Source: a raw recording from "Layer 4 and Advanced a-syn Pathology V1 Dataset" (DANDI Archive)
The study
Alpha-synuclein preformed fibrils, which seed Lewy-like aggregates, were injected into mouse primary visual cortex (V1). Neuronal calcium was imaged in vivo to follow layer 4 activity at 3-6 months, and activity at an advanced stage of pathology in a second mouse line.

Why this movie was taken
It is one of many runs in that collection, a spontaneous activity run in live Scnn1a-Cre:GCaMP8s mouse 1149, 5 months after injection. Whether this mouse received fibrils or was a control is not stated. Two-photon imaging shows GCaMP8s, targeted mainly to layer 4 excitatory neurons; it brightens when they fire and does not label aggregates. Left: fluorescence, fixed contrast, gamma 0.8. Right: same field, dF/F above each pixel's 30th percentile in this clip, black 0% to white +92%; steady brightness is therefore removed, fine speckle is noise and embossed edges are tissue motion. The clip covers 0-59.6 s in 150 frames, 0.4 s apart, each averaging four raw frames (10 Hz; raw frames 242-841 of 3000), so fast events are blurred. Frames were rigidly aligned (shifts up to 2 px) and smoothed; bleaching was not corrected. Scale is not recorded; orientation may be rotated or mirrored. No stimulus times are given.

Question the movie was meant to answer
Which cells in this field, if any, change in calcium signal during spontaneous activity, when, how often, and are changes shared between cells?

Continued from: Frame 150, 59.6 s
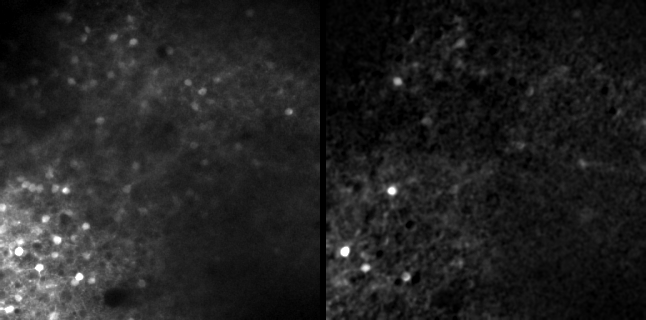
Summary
Excitatory neurons of V1, mainly in layer 4, admit calcium when they spike, so GCaMP8s brightens and then fades as calcium is cleared. Here firing was sparse, intermittent and passed between changing small sets of cells. A few neurons were active at 0 s and quieted by about 6 s. About eighteen somata then appeared together at 6.8 s and left together at about 14 s; the inactive tissue changed its fine pattern over the same period, so a shift in focal depth probably explains most of that step, with real activity on top. Staggered responses followed at 15-20 s while the tissue pattern was still changing, then another broad rise near 22-27 s. One patch neuron was raised from about 24 s, surged at 28.4 s and again at 37.6-42 s, and recovered near 49.6 s and 57.2 s. Three upper neurons were raised together at 34-35 s and at 53 s. At 59.6 s a patch cell and a margin cell surged.

Neuropil rose and collapsed repeatedly, with quiet points such as 20.4, 44.8 and 47.2 s. Almost all patch somata moved with it. In most of the sharp falls steadily bright somata lost about the same absolute light as the tissue beside them, not the same fraction, which favours a diffuse signal from unresolved dendrites and axons over a change in collected light.

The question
The movie answers this partly. Individual cells clearly change: the repeat burster (38.8 s) and the patch and margin cells (59.6 s) brighten in dF/F and raw fluorescence. Responses typically last one to several seconds; some cells show one clear rise, others several, but blurring and uneven baselines prevent reliable event counts. Many steadily bright somata change little.

Sharing is plausible within small groups, best seen in the upper trio (34.0-35.2 s and 52.8-54.0 s) and in several cells at 56.8-57.2 s. Network-wide synchrony is not established: the largest common step (6.8-14 s) coincides with a focal shift, and the broad neuropil signal also appears over a vessel, so part of it lies outside the plane. Somata staying raised as neuropil vanishes (44.8 s) show that cells do not simply follow the shared signal. Neither treatment nor pathology effects can be inferred.

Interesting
1. The repeat burster lights up processes with its soma (28.4, 38.0 s). Back-propagating bursts could be loading its dendrites, and such recurrent firing could reflect normal variation or raised excitability. I am confident of recurrence, less so of the dendritic calcium, because small focus changes could expose a process. Fast volumetric imaging with a calcium-insensitive red marker would test it, with aggregate staining afterwards.

2. The upper trio was raised together twice, about 18 s apart, and the patch and margin cells bright at 0 s are the same two that dominate at 59.6 s. Each set could share input. Confidence is moderate for the trio and low for the pair, since a few coincidences may be chance. Shuffled-event correlations across all 3000 raw frames would test this, then paired photostimulation.

3. A whole set of neurons appeared and vanished with the change in tissue pattern at 6.8-14 s. Axial shifts of several microns occur in awake mice imaged in V1 and can alter apparent correlations between activity and running (PMC7318612); arousal or movement might here drive activity and displace the brain together. The shift is fairly clear, its cause unknown. Pupil and locomotion recording, with a red structural channel, could separate them.

